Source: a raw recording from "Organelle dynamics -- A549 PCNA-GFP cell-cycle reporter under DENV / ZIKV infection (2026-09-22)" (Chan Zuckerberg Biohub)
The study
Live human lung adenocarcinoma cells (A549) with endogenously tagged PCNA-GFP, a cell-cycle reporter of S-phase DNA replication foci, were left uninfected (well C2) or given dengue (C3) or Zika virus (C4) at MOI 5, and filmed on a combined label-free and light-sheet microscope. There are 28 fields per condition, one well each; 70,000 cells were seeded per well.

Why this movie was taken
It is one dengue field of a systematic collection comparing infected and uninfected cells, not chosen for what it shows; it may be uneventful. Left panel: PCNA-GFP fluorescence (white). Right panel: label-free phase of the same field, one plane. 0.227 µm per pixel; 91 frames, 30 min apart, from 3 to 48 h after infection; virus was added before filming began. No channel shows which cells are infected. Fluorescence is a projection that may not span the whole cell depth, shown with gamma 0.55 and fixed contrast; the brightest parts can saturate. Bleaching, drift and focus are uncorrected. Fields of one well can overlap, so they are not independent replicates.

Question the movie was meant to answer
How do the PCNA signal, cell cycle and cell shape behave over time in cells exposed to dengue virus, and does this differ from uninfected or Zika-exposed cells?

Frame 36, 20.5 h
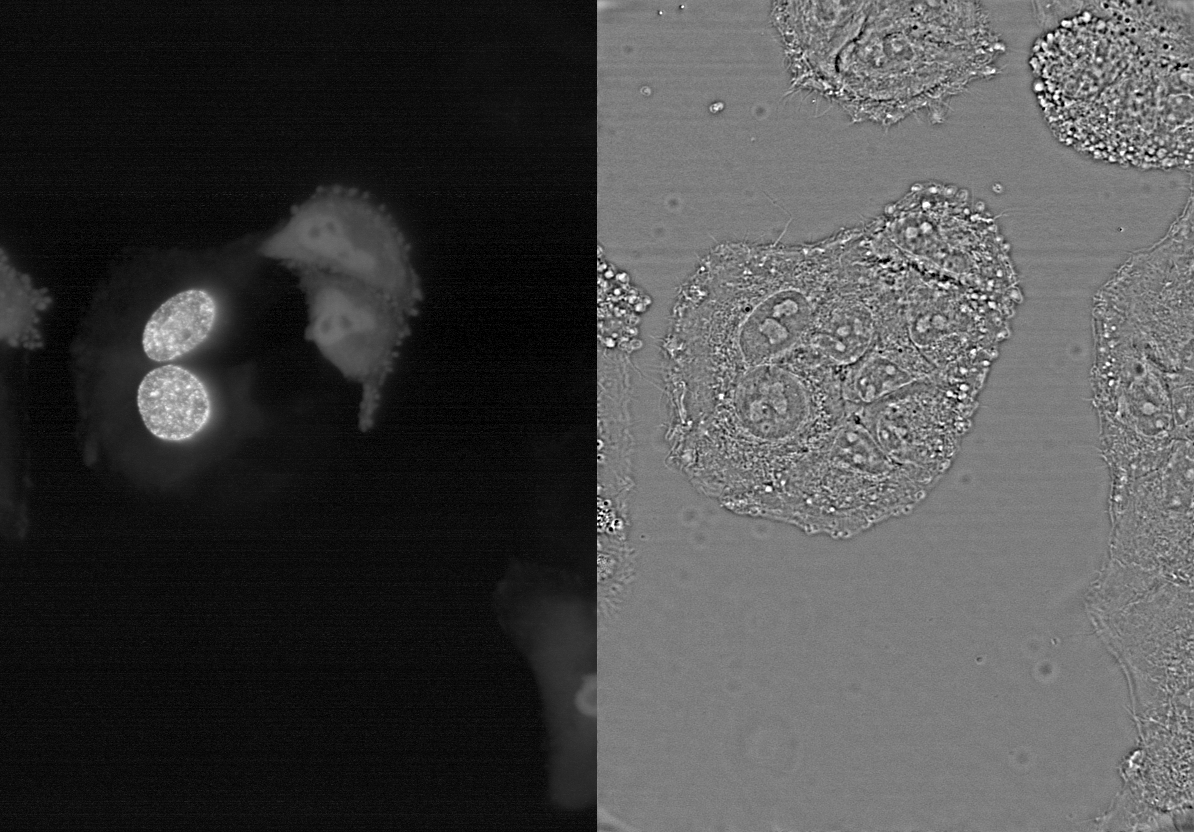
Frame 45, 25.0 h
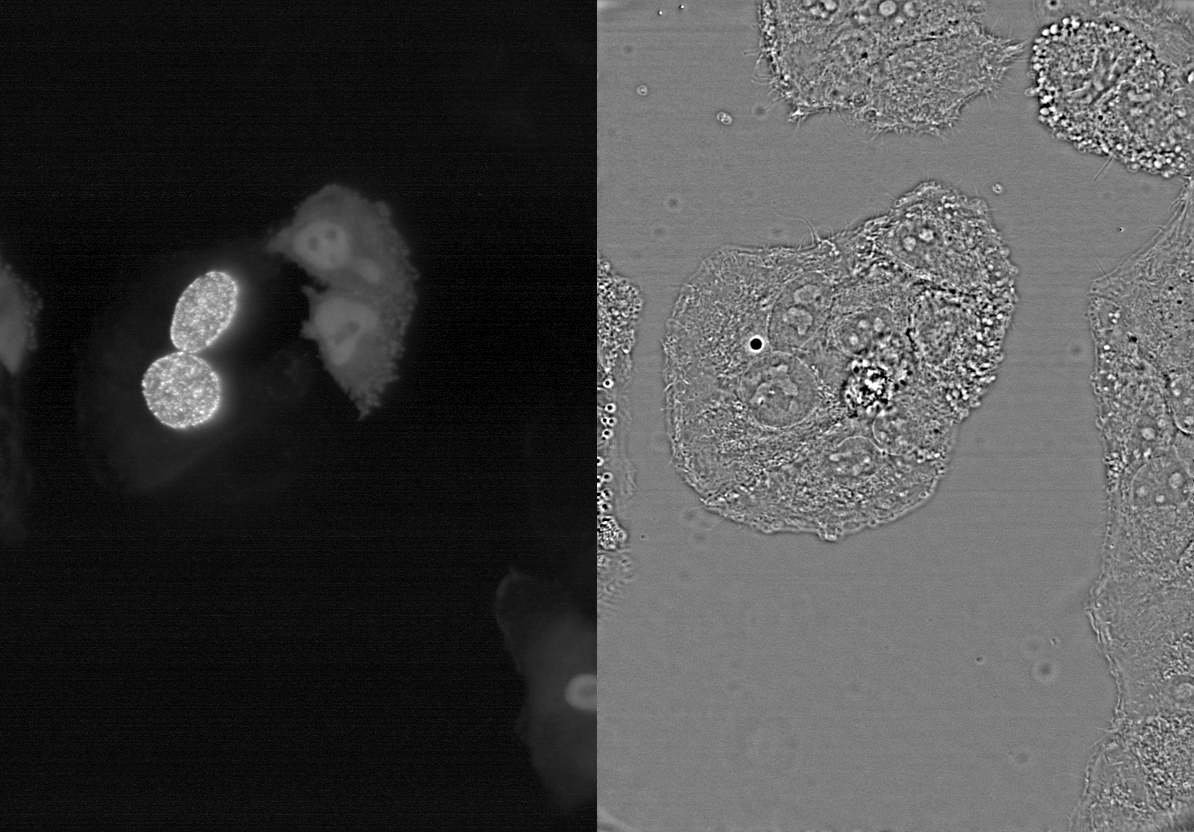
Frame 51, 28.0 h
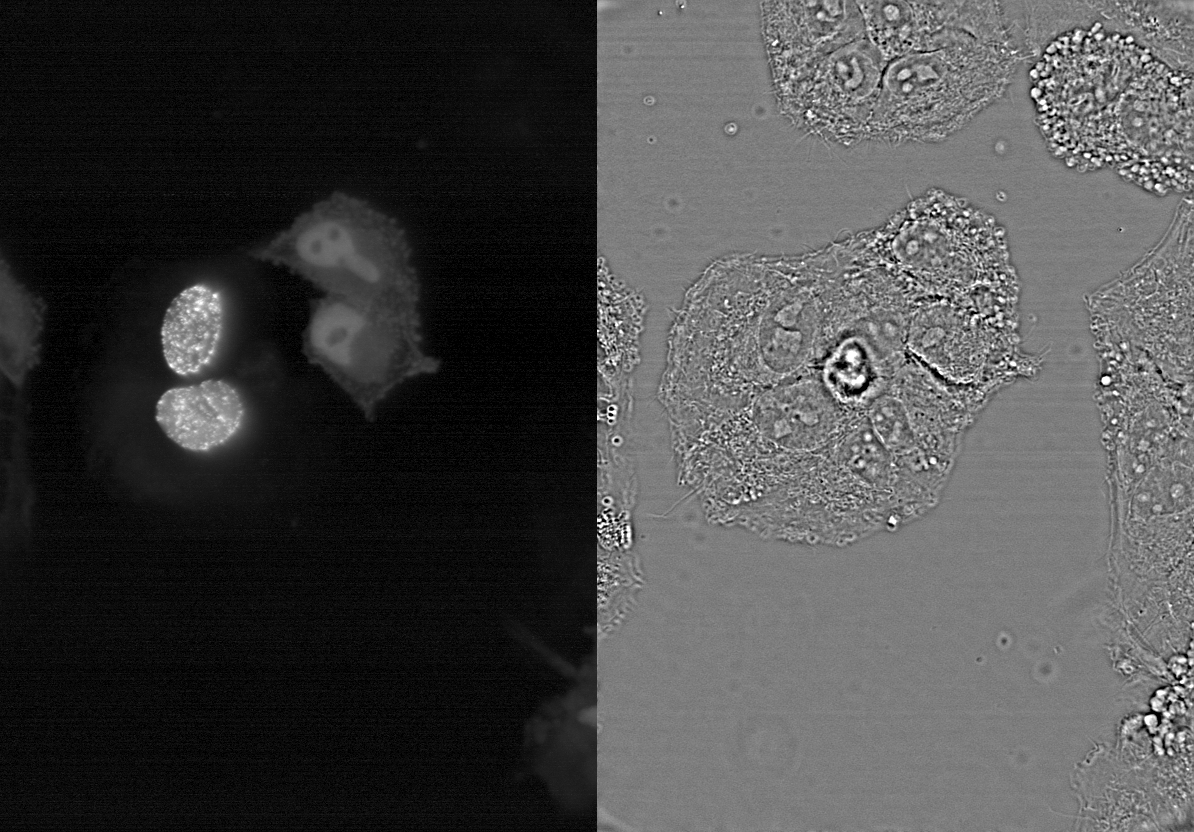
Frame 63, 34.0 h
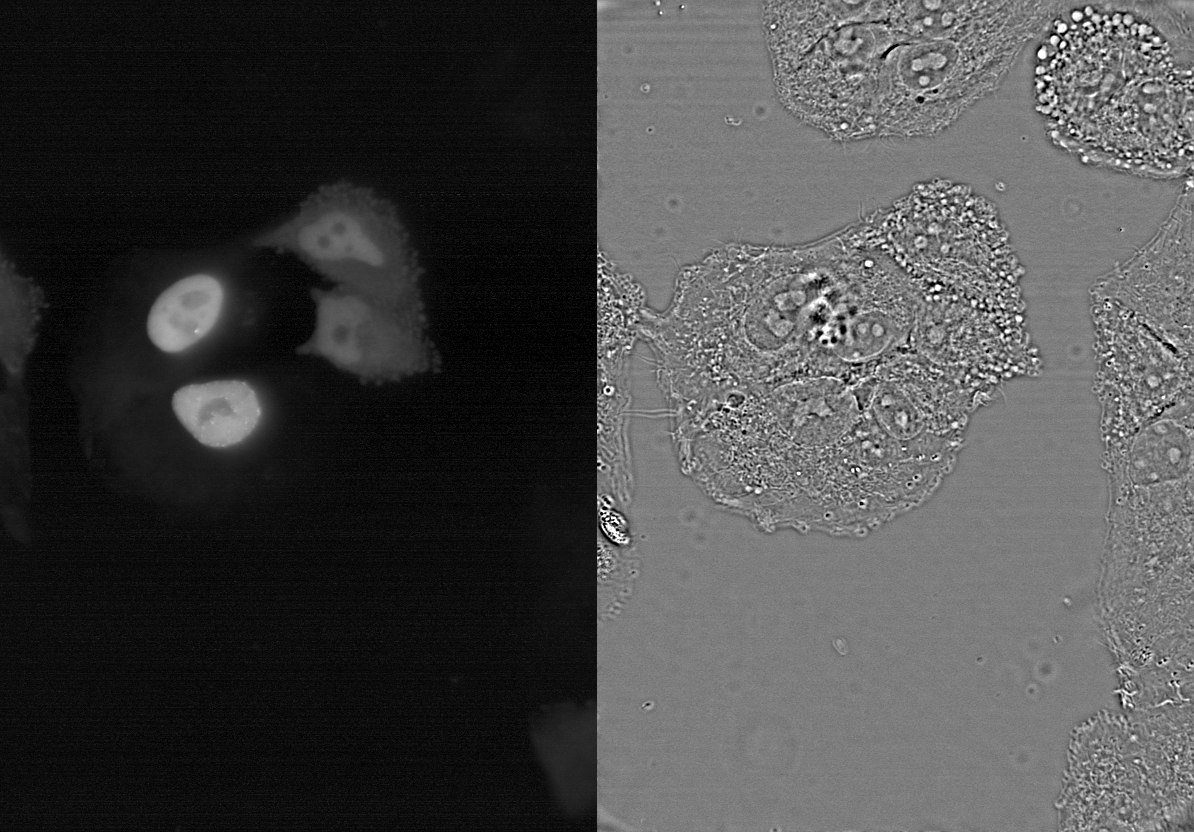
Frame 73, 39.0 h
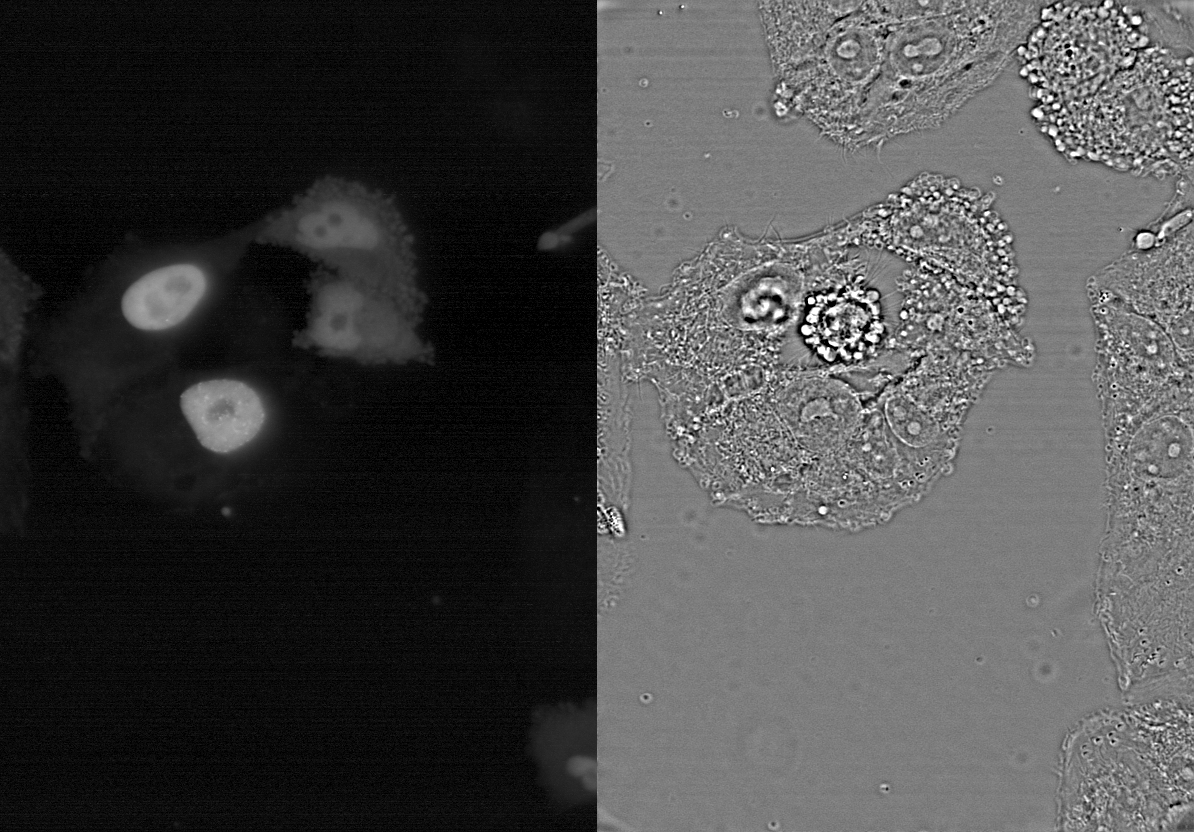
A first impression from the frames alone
Near-synchronous, reversible swelling around the nuclei of three neighbouring cells. Seen: at 28 to 31 h clear rims with sharp outlines surround the nuclei of both G1 daughters. At 29 to 31 h a honeycomb of clear vacuoles surrounds the lower long-S nucleus. Nearly all of this is gone by 32.5 h. The upper island shows no comparable vacuole ring. The episode overlaps the lower nucleus's loss of S-phase foci. Inference: cells in different cycle phases share a local, transient event, possibly dilation of ER or nuclear envelope, macropinocytic vacuoles, or an ion or volume disturbance spreading from the apoptotic neighbour. Dengue remodels ER, which makes this worth testing, but vacuoles also occur in uninfected fields.

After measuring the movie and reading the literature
Short-lived clear spaces around nuclei in dengue-exposed cells
In a dengue-exposed culture, three of about seven cells in one island showed clear, protein-poor spaces around their nuclei about 28 to 32 hours after infection, and these had mostly gone by 32.5 hours; what the spaces are, and whether the virus caused them, is untested.

The deciding tests could not be run: no ER marker, fluid tracer, viral stain, z-stack or replicate well is available. What the spaces are, and whether dengue caused them, is therefore inference.

What is seen is clear. In three of about seven cells of one island, pale spaces appear around the nuclei from about 28 h and are almost gone by 32.5 h. Two G1 sisters show a sharp crescent; the long-S cell shows a honeycomb that coarsens from fine granules. A few small spaces remain in the long-S cell.

The phase panel is one plane, and one rim leaves that plane for a frame, so focus or height could mimic opening and closing. The fluorescence projection argues against that as the whole story: GFP beside the long-S nucleus falls about 30-42% and recovers, and GFP-poor bands lie under the crescents. The support is uneven. The outer zone also dipped slightly, the phase baseline drifts, and in the lower sister exclusion passes the pre-event range in only three frames. The projection may not span the whole cell, so complete closure is not proved. Excerpting did not create the event: every frame from 48 to 63 was viewed and none is repeated.

The sisters' outlines enclose a rounded granular body as well as the nucleus. It resembles a flavivirus replication compartment (PMC10754076) but carries GFP here, unlike a rounded GFP-poor body in a Zika cell.

Similar honeycomb occurs in 2 of 5 other movies, dengue 0092 and Zika 0003. Only one of those cells, in 0092, opened and largely closed again (27.0 to about 28-29 h); about five others persisted while watched. Reversal is thus not the rule. None of the sampled frames of two uninfected movies shows the thin-walled form, though round dark vesicles occur there.

The long-S nucleus loses its foci as the honeycomb grows, and shrinks about 20%, but shrinkage begins earlier and a neighbour without honeycomb also leaves S phase within 1.5 h. With one cell, coincidence is as likely. Two of three affected cells die at 40.5-41.5 h, but an unaffected neighbour dies before them.

I favour temporary dilation of ER-like membrane (about 50%), with endo-lysosomal swelling next. The nearest paper I opened, PMC6971992, describes ER-derived vacuoles in Zika infection ending in death; PMC11581322 shows that transient virus-associated vacuoles are known elsewhere. What may be left as new is opening and closing within hours in dengue-exposed cells, from four cells in two fields of one well.

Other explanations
1. Endo-lysosomal or macropinocytic vacuoles (about 25%). For: uninfected 0076 cells make perinuclear vesicles; BK virus gives transient endo-lysosomal vacuoles. Against: control vesicles are round, strongly dark and lasted at least 10 h in the cell followed. Untested for want of a tracer.
2. Ion, volume or mechanical disturbance from a dying neighbour (about 12%). For: a debris body lies within the island from 24.5 h; in 0092 adjacent cells vacuolate one after another. Against: other cells touching the debris show none, and debris precedes the rims by about 3 h.
3. Well-level disturbance (about 8%). For: dengue-well onsets cluster at about 27-31 h in 3 of 3 fields, counting the different form in 0106. Against: most cells do not respond and onsets are staggered; Zika onset is about 38 h. Synchronous infection would give the same clustering.
4. Outer nuclear membrane separation alone (about 3%). Against: the rim encloses more than the nucleus and is micrometres wide, against 38-180 nm in published ER stress.
5. Focus or height change only (about 2%). For: the lower rim leaves the plane at frame 53 and returns. Against: matching GFP loss.
Chance synchrony among three neighbours, two of them sisters, is not excluded. Foci loss: ordinary exit from S phase is at least as likely as a stress effect.

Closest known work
Nearest opened: PMC6971992 (passages), review of Zika citing Monel 2017: time-lapse and EM show extensive ER-derived vacuoles ending in paraptosis-like death. Same: large cytoplasmic vacuoles with a flavivirus. Left as possibly new: dengue exposure and closing within hours. Monel 2017 itself was not read; an identifier tried from memory was unavailable.
PMC9555206 (opened, passages): Zika vacuoles in neural progenitors, more at 72 h. Differs in virus and cells; no reversal in the passages.
PMC10754076 (opened, passages): Zika and dengue concentrate ER in perinuclear replication compartments; >80% of Zika-infected cells at 32 h. Resembles the juxtanuclear body; no fluid vacuoles in the passages.
PMC10264389 (opened, passages): reversible outer nuclear membrane swelling in drug-induced ER stress; nanometre scale, no virus.
PMC11581322 (opened, passages): transient, focal, endo-lysosomal vacuoles with BK polyomavirus; so transient virus-associated vacuolation as such is known.
PMC2045667 (abstract only): dengue induces the unfolded protein response in A549. PMC8121593 (abstract only): vacuolation of monocytes exposed to dengue.

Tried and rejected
Whole-field dark-blob counter: rose smoothly in all six movies and missed the visible main-movie event, so its result counts neither for nor against. First segmentation merged nuclei; replaced by watershed. Last contact sheets of controls, 0092, 0106 and Zika could not be shown because the picture limit was reached, so absence in controls rests on checks. GFP exclusion could not be tested in the 0092, 0106 or control vacuolated cells because their cytoplasm is too dim. Repeated frames rejected; focus alone judged unlikely, not fully excluded. Vacuolation as a cause of death or foci loss: not established, and the earlier death of an unaffected neighbour speaks against specificity.

